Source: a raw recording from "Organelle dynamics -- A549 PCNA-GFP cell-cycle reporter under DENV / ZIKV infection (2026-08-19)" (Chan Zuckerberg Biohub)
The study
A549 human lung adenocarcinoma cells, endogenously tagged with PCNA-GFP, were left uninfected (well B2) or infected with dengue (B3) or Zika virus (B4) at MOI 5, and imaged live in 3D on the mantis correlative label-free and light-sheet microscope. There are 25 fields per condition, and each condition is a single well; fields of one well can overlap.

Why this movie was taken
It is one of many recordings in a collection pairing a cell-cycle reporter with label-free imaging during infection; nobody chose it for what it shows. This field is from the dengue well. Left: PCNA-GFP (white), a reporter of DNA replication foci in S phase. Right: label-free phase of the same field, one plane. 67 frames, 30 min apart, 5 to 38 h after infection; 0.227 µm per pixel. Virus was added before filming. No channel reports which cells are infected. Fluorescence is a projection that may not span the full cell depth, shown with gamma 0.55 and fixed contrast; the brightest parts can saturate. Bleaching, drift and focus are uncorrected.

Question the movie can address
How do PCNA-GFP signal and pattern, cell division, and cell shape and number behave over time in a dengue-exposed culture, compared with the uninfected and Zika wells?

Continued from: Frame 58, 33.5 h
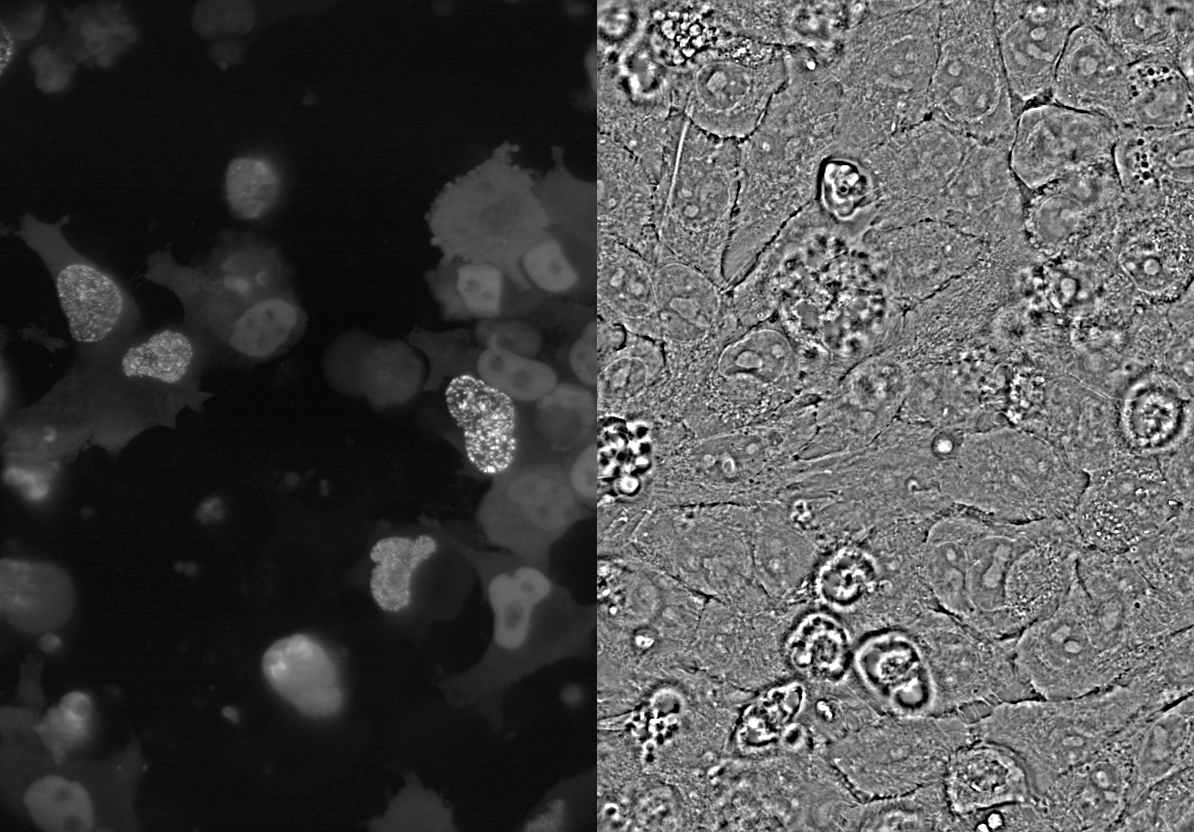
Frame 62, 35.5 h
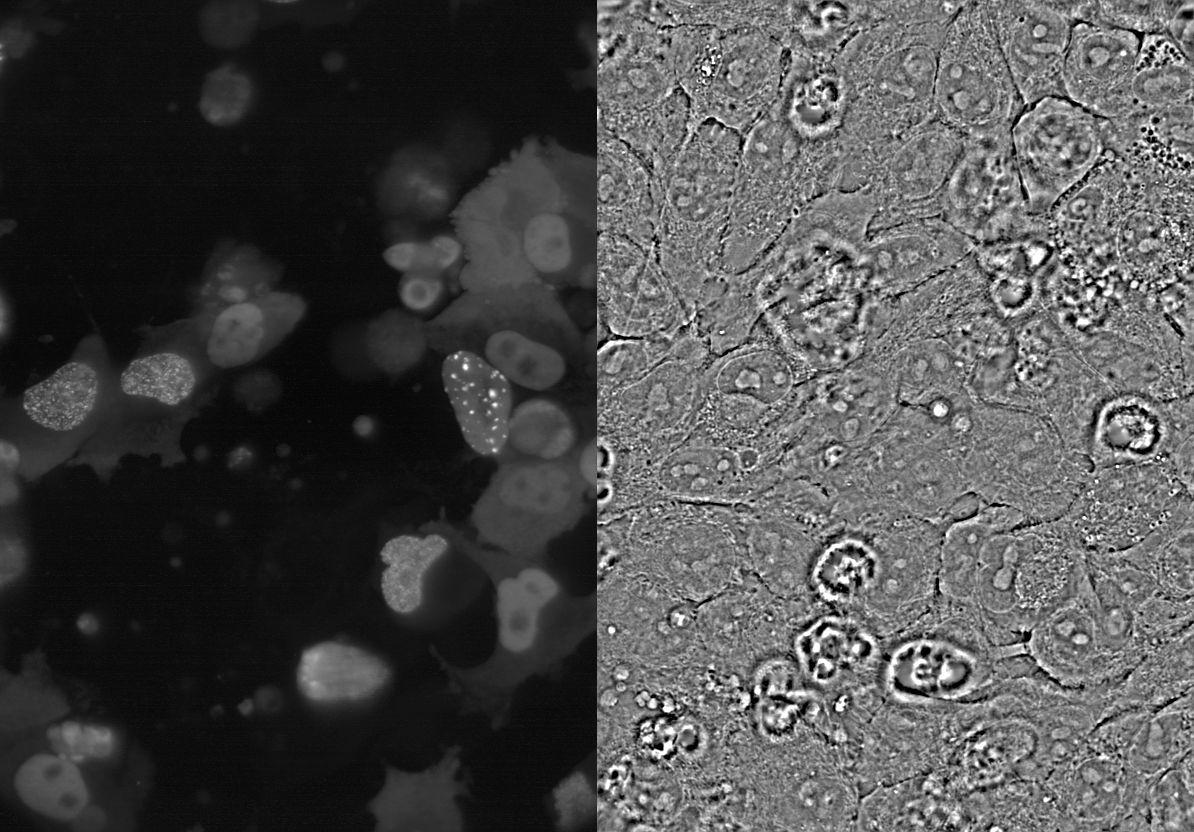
The large oval nucleus is nearing the end of genome replication. Its PCNA gathers from many coarse foci into fewer large ones by 34.5 to 35.0 h, and by 35.5 h only sparse, bright dots remain on a smoother nucleoplasm. Most clamps have probably come off finished DNA, leaving the last late-replicating regions. The two left-hand nuclei and the indented lower nucleus stay finely speckled. The lower one has now been in S phase for about 8 h without coarsening, so replication timing still varies widely between cells.

Near the spiky, spread product of the 27.0 h division, the small cell with a smooth, angular nucleus dies. Its nucleus is intact at 34.5 h, lost by 35.0 h, and replaced by several small, rounded PCNA-containing bodies, one ring-like, beside bright blebs in phase. This fragmentation suggests apoptosis rather than division.

The compact remains of the cell that collapsed by 24.5 h are still in view, bright and refractile. Dead bodies can therefore stay on the sheet for 11 h or more, so the number of rounded bodies at any moment overstates the current death rate. I confirm no new daughters, and infection remains unmarked.

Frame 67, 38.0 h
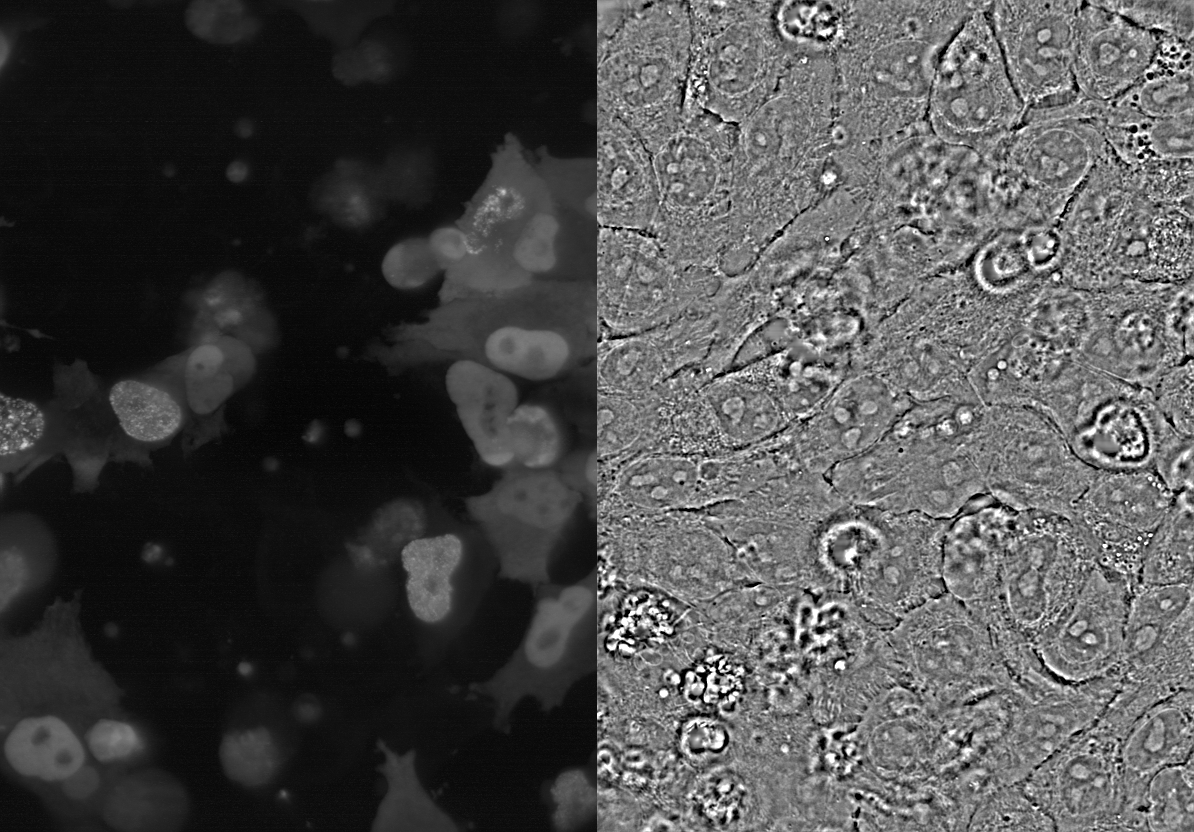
Replication ends cleanly in one cell while its neighbours keep dying. The large oval nucleus sheds its last late-S dots by 36.0 h and stays smooth and intact to 38.0 h, so it is probably in G2, though filming ends before any mitosis. The farther-left nucleus coarsens its foci, while the indented lower one stays finely speckled after at least 10 h of S phase.

The bright remains of the cell that collapsed by 24.5 h disappear between 36.0 and 36.5 h. A dim, blebbed mass and a faint sphere appear nearby, so the body either ruptured at last and lost its PCNA or drifted off the sheet. Two PCNA-poor cells at lower left become coarsely granular by 36.0 h, then contract into compact masses, also probably dying.

In the spread upper product of the 27.0 h division, irregular bright foci appear by 37.5 h beside a smooth nucleus that may belong to a neighbour. Its own nucleus loading PCNA for replication or repair, or overlying debris from the dead body touching it, could explain them.

The culture thus still replicates at 38 h amid recurrent death; attributing either to dengue requires the other wells and an infection marker.

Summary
In these A549 cells, PCNA clamps load onto replicating DNA as foci, return to the nucleoplasm when S phase ends, and fill the whole cell when the nuclear envelope breaks down in mitosis. From 5 to 16 h the sheet mostly cycled. Several nuclei coarsened and then lost their foci (8.0 to 12.0 h), G2 lasted about 1.5 to 3 h in the cells followed, and PCNA-expressing cells divided at 7.5 to 8.0 h, 11.5 to 12.0 h and 13.0 to 13.5 h, with PCNA back in daughter nuclei about 1 to 1.5 h later. One probable daughter entered S phase again at 18.5 h, about 6.5 h after its birth. One apoptotic-looking death occurred as early as 7.5 h, but deaths became frequent from 19.0 h. The giant, probably binucleate cell collapsed then, after at least 13.5 h of speckling, and a lobed nucleus condensed at 24.5 h as it finished S phase. Other cells blebbed, fragmented, or swelled and ruptured. PCNA-poor cells kept dividing amid these deaths (24.5 to 26.5 h). The last clear split, at 27.5 h, gave ruffled products without PCNA-enriched nuclei. Replication nevertheless continued: one nucleus finished S phase at 36.0 h and another was still speckled at 38.0 h.

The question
Partly. In this dengue-exposed field PCNA cycles throughout, divisions run to 27.5 h with none confirmed later, and dead bodies accumulate. Strongly granular or refractile texture, a rough index of blebbed and rounded bodies, rises from about 7% of the phase area before 11 h to about 18% after 32 h, with a step at 19 h. A second field of the dengue well goes from 4 to 23% and one Zika field from 3 to 11%, while three uninfected fields stay near 3% or below. PCNA-positive area falls from about 20 to 13% here and from about 9 to 3% in the Zika field, but shows no comparable loss in the uninfected fields. The excess death is therefore seen in the exposed wells and not in the uninfected one. This supports a viral effect, and flaviviruses can activate or inhibit apoptosis (PMC8024479), but does not prove one: each condition is one well, the uninfected fields look sparser, this field began higher, the index includes vesicle-packed living cells, and no marker shows infection. Bodies also persist, one for about 12 h after its collapse, and dim PCNA could reflect bleaching, focus or leakage. Late divisions were not compared between wells.

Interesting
1. Two slow replicators died: the giant cell during S phase, the lobed nucleus near its end, after about 16 h. Replication stress, polyploidy or infection could link slowness to death. Confidence is high for the events, low for a link. Track S-phase length against fate in all wells, with γH2AX, cleaved caspase-3 and dengue NS3 or E staining.

2. At least two nuclei crumpled while carrying foci, then reopened and stayed speckled (20.0 to 22.5 h; 28.0 to 31.0 h). Neighbours or cytoskeletal contraction may squeeze nuclei without stopping replication. Confidence is moderate. Image lamin and actin in 3D, inhibit myosin II, and pulse with EdU.

3. A PCNA-poor, vesicle-packed cell swelled into a vacuolated sphere (25.5 to 27.0 h) and apparently ruptured by 28.0 h, unlike the shrinking, blebbing deaths. This could be a lytic or vacuolating death. Confidence is moderate for swelling, low for mechanism. Test with a membrane-impermeant dye, an ER marker, caspase or necroptosis inhibitors, and viral antigen staining.

